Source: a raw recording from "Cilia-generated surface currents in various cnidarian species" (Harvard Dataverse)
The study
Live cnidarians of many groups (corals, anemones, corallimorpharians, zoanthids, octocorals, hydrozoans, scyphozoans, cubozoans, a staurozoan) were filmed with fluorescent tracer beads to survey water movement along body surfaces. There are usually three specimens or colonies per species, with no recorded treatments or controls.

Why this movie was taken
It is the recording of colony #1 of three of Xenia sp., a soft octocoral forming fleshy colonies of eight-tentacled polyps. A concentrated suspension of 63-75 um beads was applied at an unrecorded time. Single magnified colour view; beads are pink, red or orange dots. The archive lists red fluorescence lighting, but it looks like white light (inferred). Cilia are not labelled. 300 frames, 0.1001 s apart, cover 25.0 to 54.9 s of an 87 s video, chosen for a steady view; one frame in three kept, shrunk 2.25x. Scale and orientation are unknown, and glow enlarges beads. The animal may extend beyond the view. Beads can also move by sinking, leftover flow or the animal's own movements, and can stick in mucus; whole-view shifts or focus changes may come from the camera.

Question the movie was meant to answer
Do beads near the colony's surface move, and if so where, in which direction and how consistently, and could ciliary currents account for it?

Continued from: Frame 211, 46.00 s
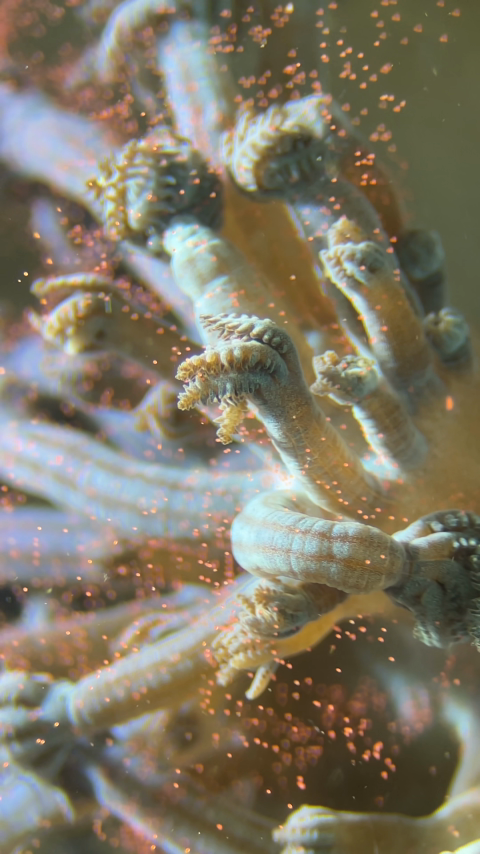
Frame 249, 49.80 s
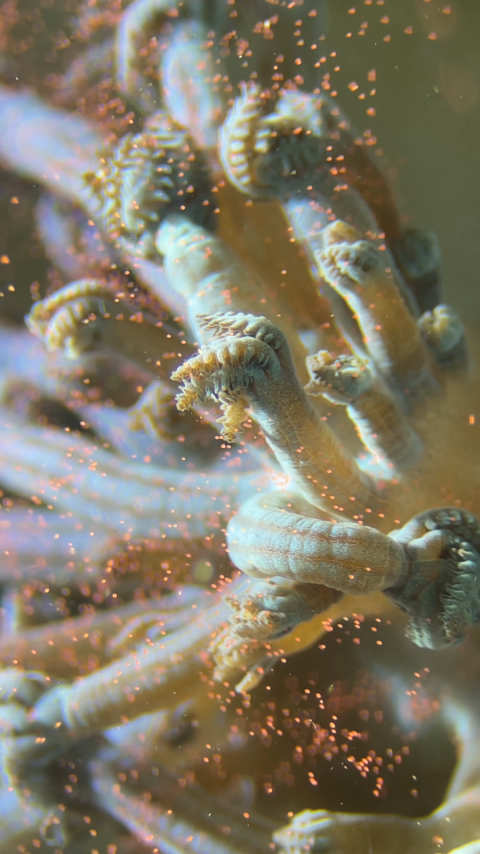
The *Xenia* polyps continue pulse-like strokes on separate schedules while bead-laden water converges on the colony. The polyp beyond the central crown reopens by 47.3 s, stays spread past 49.2 s, then folds into a compact head by 49.8 s. This is at least its fourth closure, with gaps of about 8, 5.5 and 4.5 s, supporting a recurring, loosely timed muscle contraction, with the column again nearly still.

Beneath the bent column, the projecting tentacle tucks in by 47.9 s and slowly unfolds by 49.8 s. This tuck comes roughly 12 s after its last noted one, against about 7 s before, so this tentacle either skips strokes or is irregular. The side-column crown keeps its tentacle raised until about 48.5 s before dropping it.

Over the pale columns and in the gaps between them, beads move toward the colony base at about 0.1 mm/s, the faster ones at nearly 0.3 mm/s, while the bead patch below hardly shifts. The movement is steady rather than jerky, so it does not follow individual tentacle strokes. Its direction along the columns would suit ciliary transport, but beads away from tissue go the same way, which suggests broader water movement. Sinking alone should not draw beads sideways from several sides.

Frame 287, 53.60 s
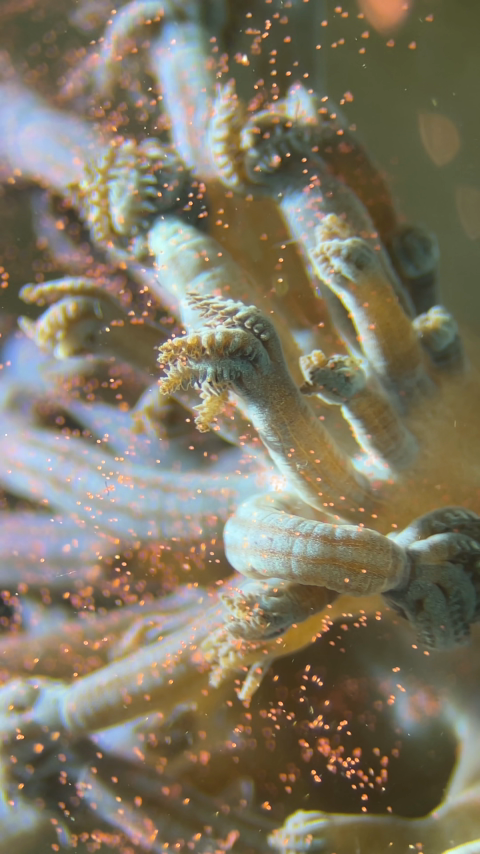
The *Xenia* polyps keep up separate, partial strokes, and the inward drift of water around them strengthens. The polyp beyond the central crown slowly reopens and is spread again by about 51.7 s, folds into a compact head between 52.3 and 52.8 s, and is still gathered at 53.6 s. This closure comes about 3 s after the last, against gaps of about 8, 5.5 and 4.5 s earlier. Repeated muscle contraction is thus well supported, but its timing is irregular or changing.

The side-column crown raises its tentacle during 50-51.5 s, drops it within about 0.4 s by 52.0 s and lifts it again by 53.6 s. The crown behind the projecting tentacle rounds up near 51.7 s, and an upper crown more gradually parts a curled tentacle from the rest.

Beads now approach the colony base from several sides: along the pale columns, past the upper crowns and from below. Typical speeds are 0.1-0.2 mm/s, the fastest about 0.3 mm/s, while the bent column hardly moves. In pulsing *Xenia*, tentacle strokes draw in new water mainly from beneath the polyp [PMC12377810], so entrainment by the colony is plausible. Cilia could add to this, but the stream spans gaps between columns, so tissue-bound transport cannot be isolated.

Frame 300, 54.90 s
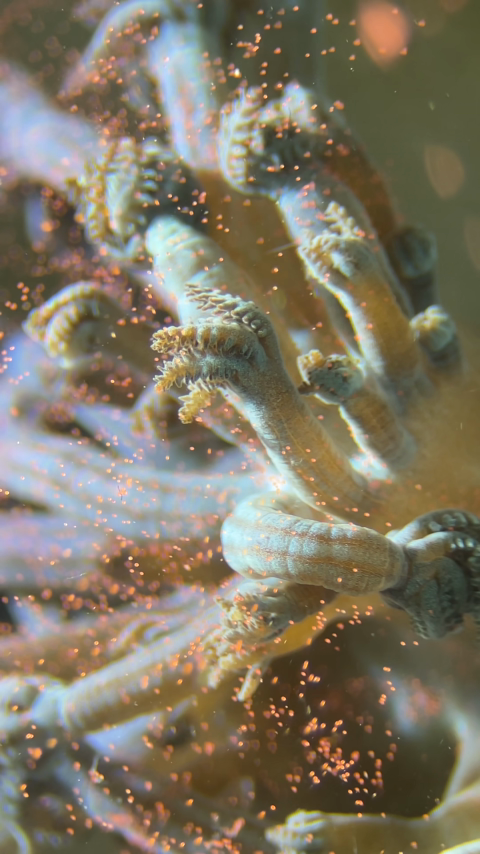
The *Xenia* side-column crown closes again, while the polyp beyond the central crown reopens, so separate timing persists to the end. The side-column crown holds its tentacle raised until 54.0 s and folds it down by about 54.4 s, some 2.4 s after its last drop. Its fast inward stroke fits muscle contraction. The polyp beyond the central crown, closed since about 52.7 s, slowly loosens and is spread again by 54.9 s. An upper crown swings its parted tentacle back against the rest.

Beads just beyond the folding tentacles drift slowly toward the crown with no outward kick, so this partial stroke drives no visible jet. Over the pale columns, past the upper crowns and from below, beads still converge on the colony base at about 0.1-0.3 mm/s, and about three in four moving beads now head inward. The inflow does not pause or surge with the stroke.

Early outward motion fits leftover delivery flow, but this later, strengthening inflow does not. Summed pulsing by many polyps, slow recirculation in the dish and ciliary currents along the columns are all possible. Because the inflow also fills the gaps between columns, ciliary transport is not demonstrated, but it is not excluded either.

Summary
*Xenia* polyps are water-filled muscular columns that curl, bend and spread their tentacles. In related xeniids, pulsing stirs the water for gas exchange, and algal symbionts commonly supply much of the nutrition.

At 25.0 s several polyps were contracted, with wrinkled columns and curled crowns. Water probably disturbed by bead delivery swept through the lower polyps; a brief stretch of the whole view exaggerated bead streaking at 25.3 s. By 25.7 s the bead cloud was spreading, and at 26.2 s it formed a curved band, probably a swirl. Beads across the view streamed away from the colony base and slowed, nearly stopping over the pale columns by about 36 s.

From 29 to 55 s, polyps made local, partial tentacle strokes on separate schedules. One small-crown tentacle tucked and reopened near 29, 36 and 48 s. The polyp beyond the central crown closed near 31.6, 39.9, 45.4, 49.8 and 52.8 s, with its column nearly still, favouring muscle contraction over sway. The side-column crown dropped a raised tentacle near 30, 33, 36.5, 41.6, 43.9, 48.6, 51.8 and 54.2 s. No single stroke visibly drove a bead jet.

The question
Partly answered. Beads moved in two phases. At 25-30 s they moved fast and mostly outward, then slowed, which fits leftover delivery flow. From about 42 s they converged on the colony base, over the pale columns, past the upper crowns and from below. This inflow strengthened to about 0.1-0.3 mm/s, with about three in four moving beads heading inward by the end. It was steady, reversed the early direction and came from several sides, so neither leftover flow nor sinking alone explains it well. Ciliary currents along the columns could contribute. However, beads in the gaps between columns moved too, and pulsing xeniids draw water in mainly from beneath the polyp [PMC12377810], so entrainment by many polyps or slow recirculation in the dish is at least as plausible. In a stony coral, ciliary vortices reach only about 0.2-0.5 mm across [PMC7200650]. Bead contact with tissue is uncertain, so cilia are neither demonstrated nor excluded.

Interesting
1. One polyp's closures came about 8, 5.5, 4.5 and 3 s apart, while the side-column crown stroked every 2-5 s without a trend. This could mean local pacemakers, one of them recovering after disturbance; fully pulsing *Xenia umbellata* cycles in about 2.3 s [PMC12377810]. Confidence is high for independent strokes, low for recovery. Test: film many polyps at full frame rate, before and after bead-free and bead-containing water puffs.

2. The central column looks smoother and longer at 54.9 s than at 25.0 s, with its crown displaced more than its base. It may be slowly relaxing and refilling with water after contraction. Confidence is moderate, because the view also shifted. Test: measure column length in calibrated, fixed-camera recordings with repeated puffs and muscle relaxants.

3. The bent column carries lengthwise tan bands, clearest at 42.2 and 54.9 s. They could mark mesentery attachments or concentrated algal symbionts. Confidence is high for the bands, low for their cause. Test: compare chlorophyll fluorescence with cross-sections of healthy and bleached polyps.

